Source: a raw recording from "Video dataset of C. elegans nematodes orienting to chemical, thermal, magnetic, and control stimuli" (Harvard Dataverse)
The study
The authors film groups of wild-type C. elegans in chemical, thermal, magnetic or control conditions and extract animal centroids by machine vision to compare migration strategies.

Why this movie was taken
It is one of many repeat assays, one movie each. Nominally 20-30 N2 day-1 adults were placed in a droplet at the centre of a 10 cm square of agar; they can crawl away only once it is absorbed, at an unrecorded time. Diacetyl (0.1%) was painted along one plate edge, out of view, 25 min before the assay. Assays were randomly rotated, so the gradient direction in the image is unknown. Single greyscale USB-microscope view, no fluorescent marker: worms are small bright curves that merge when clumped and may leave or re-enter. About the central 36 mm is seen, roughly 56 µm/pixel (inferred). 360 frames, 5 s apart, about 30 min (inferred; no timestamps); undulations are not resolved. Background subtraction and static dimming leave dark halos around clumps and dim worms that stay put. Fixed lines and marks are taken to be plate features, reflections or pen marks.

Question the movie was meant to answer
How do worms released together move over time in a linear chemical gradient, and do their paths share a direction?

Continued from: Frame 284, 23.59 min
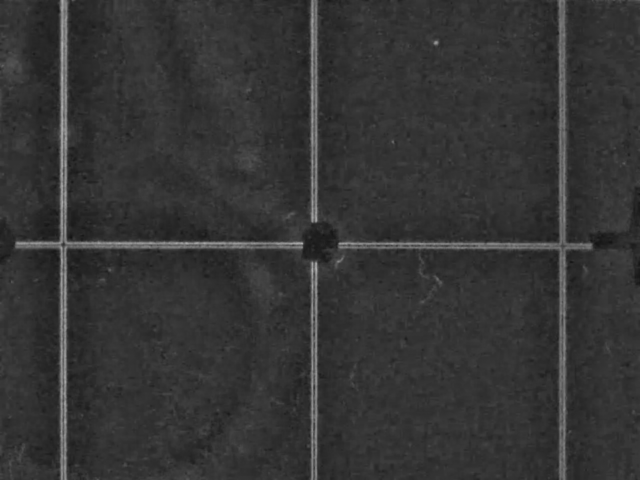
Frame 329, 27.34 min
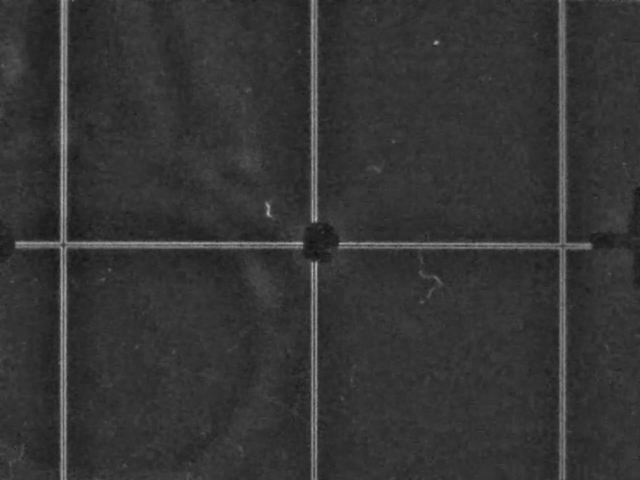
The last worms make long trips, and those that reach the favoured side stay out longer than the one that tries the other. The traveller already far out wanders 12-16 mm from the release point, turns several times, and leaves on the favoured side by about 25.6 min. A second worm quits the patch around 24.5 min, reaches 10.5 mm on the same side by 25.4 min, doubles back, loops, and by 27.34 min is the faint worm about 5 mm out, averaging 0.16 mm/s. A third runs the opposite way, gets 7 mm out by about 25.1 min, then turns and heads straight back to the patch by 25.6 min at roughly 0.25 mm/s. It circles the patch, swinging about 5 mm out around 26.8 min, and is 3 mm away at the end. Motor output is clearly intact after nearly half an hour.

The third worm's return fits a turn triggered by falling AWA input, but local search pulling it back to the release point would look the same. The second worm's return from the favoured side shows that any upward bias is weak now; adaptation to diacetyl, a shallow gradient or continued AWC- and AIB-promoted turning could explain that. These few worms are also a biased remainder, since most runners have left.

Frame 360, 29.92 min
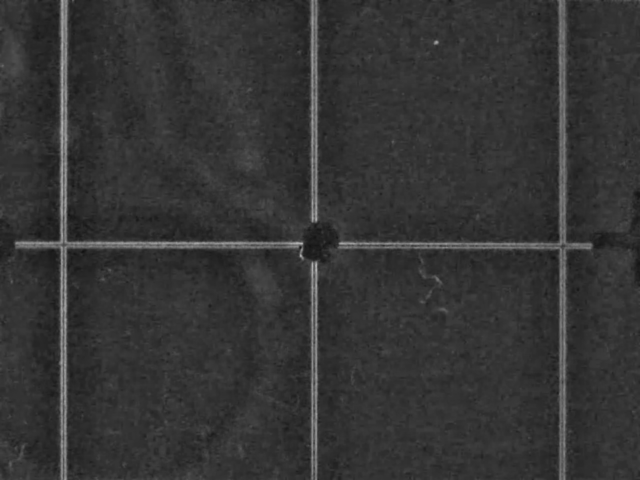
The last visible worms split again between local search and travel. The worm that had been 5 mm out comes back to the release point and stays. Between 28.67 and 29.92 min what is probably this animal crosses the patch twice and follows its edge. Attractant traces left by the droplet could still trigger turns there, through AWC- and AIB-promoted reorientation.

Another is coiled into a ring about 3 mm out on the sparse side at 27.75 min, consistent with an omega turn. It moves a little farther that way, curves back, passes the patch by about 28.7 min and runs out on the favoured side at about 0.2 mm/s. It turns back near 29.5 min and heads outward again, about 8 mm away at the end. Repeated correction after moving the wrong way fits AWA-guided turning, but one animal cannot distinguish this from chance.

A third, seen far out on the sparse side at 28.67 min, probably re-entered from beyond the view. It moves inward about 3 mm, turns sharply around 29.09 min, and has left again by the end. It is a reminder that not every worm settles on the favoured side.

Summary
Worms crawl by passing dorsoventral muscle waves along the body, and reorient by reversals, sharp turns or gradual bending. In other work, AWA neurons sense diacetyl through ODR-10 and excite AIA, which suppresses reversals as odour rises, while AIB promotes turns when odour falls [PMC6894930]. Here the group began as one clump (0.00 min). Worms escaped singly from about 0.2 min, probably as the liquid was absorbed, and crawled at roughly 0.2-0.28 mm/s. Exits came in a burst from about 3.9 to 5.7 min, all on one half of the plate. Others repeatedly returned to the release point from 5.5 to about 13 min, while distant worms doubled back, coiled or curved onto new courses. By 13.25 min the clump had dissolved into separate animals. Five or six remained nearby at 16.09 min and about three at 19.84 min. A few kept searching or wandering until the end, when one worm was still at the patch edge (29.92 min). Local search probably competed with odour-guided travel, but no neuron was observed.

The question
The movie answers most of this. Worms are released in a staggered way, make forward runs broken by turns, often return, and gradually leave the view. Their paths do share a direction, loosely: 24 of 26 tracked outward crossings of a circle 8 mm from the release point fell on one half, from 0.7 min to the end, with the 25-75% of the paths' variety lying in wide scatter around that axis rather than one heading. Distant worms drifted that way at about 0.05 mm/s on average, most strongly in the first 8 min, against less than 0.005 mm/s in two no-stimulus assays, where exits were more scattered (17 of 27 and 9 of 14 in the best half). The bias came with unequal turning: worms made about 0.6 sharp turns per minute when heading to the favoured side and 2.8 when heading away, and this held among outward-moving worms alone. Control worms turned about equally often either way (1.3-1.6 per minute). No gradual bending toward the favoured side was detectable. This matches biased sharp turns, as in other work on chemotaxis, more than steering. Three other diacetyl assays showed the same turning bias toward the same side of the view, but only one had as strong a drift and clustering. Whether the favoured side is up the gradient is likely but not proven, because its direction is not recorded. Worms that re-enter may be counted twice, and by 29.92 min those visible are a biased remainder.

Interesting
1. Worms kept returning to the release point, even after moving several millimetres away (8.83, 10.00, 25.6, 29.92 min). Local search or traces left by the droplet could cause this. I am confident of repeated returns, but not of the cause. Compare clean buffer, worm-conditioned buffer and worm-free mock droplets, with and without AWC ablation.

2. Worms turned sharply far more often when heading away from the favoured side, and later exits still favoured it (14-16, 23, 25.6 min), though drift weakened after about 8 min. Uneven drying or trail following could start a one-sided exit but would not easily make turning depend on heading far from the clump. I am fairly sure of the bias; that diacetyl causes it is probable. The weakening could be adaptation, a flattening gradient or early loss of the best climbers. Record gradient direction, rotate it independently of the plate and camera, and test *odr-10* mutants.

3. Some worms ran more than 10 mm while others searched for many minutes. These may be different behavioural states, or chance from one slowly falling turn rate [PMC12310198]. Some animals did both: one searched for over 20 min, then ran out (from about 20.8 min). Track single worms, retest runners and stayers, and image AWA and AIB calcium.

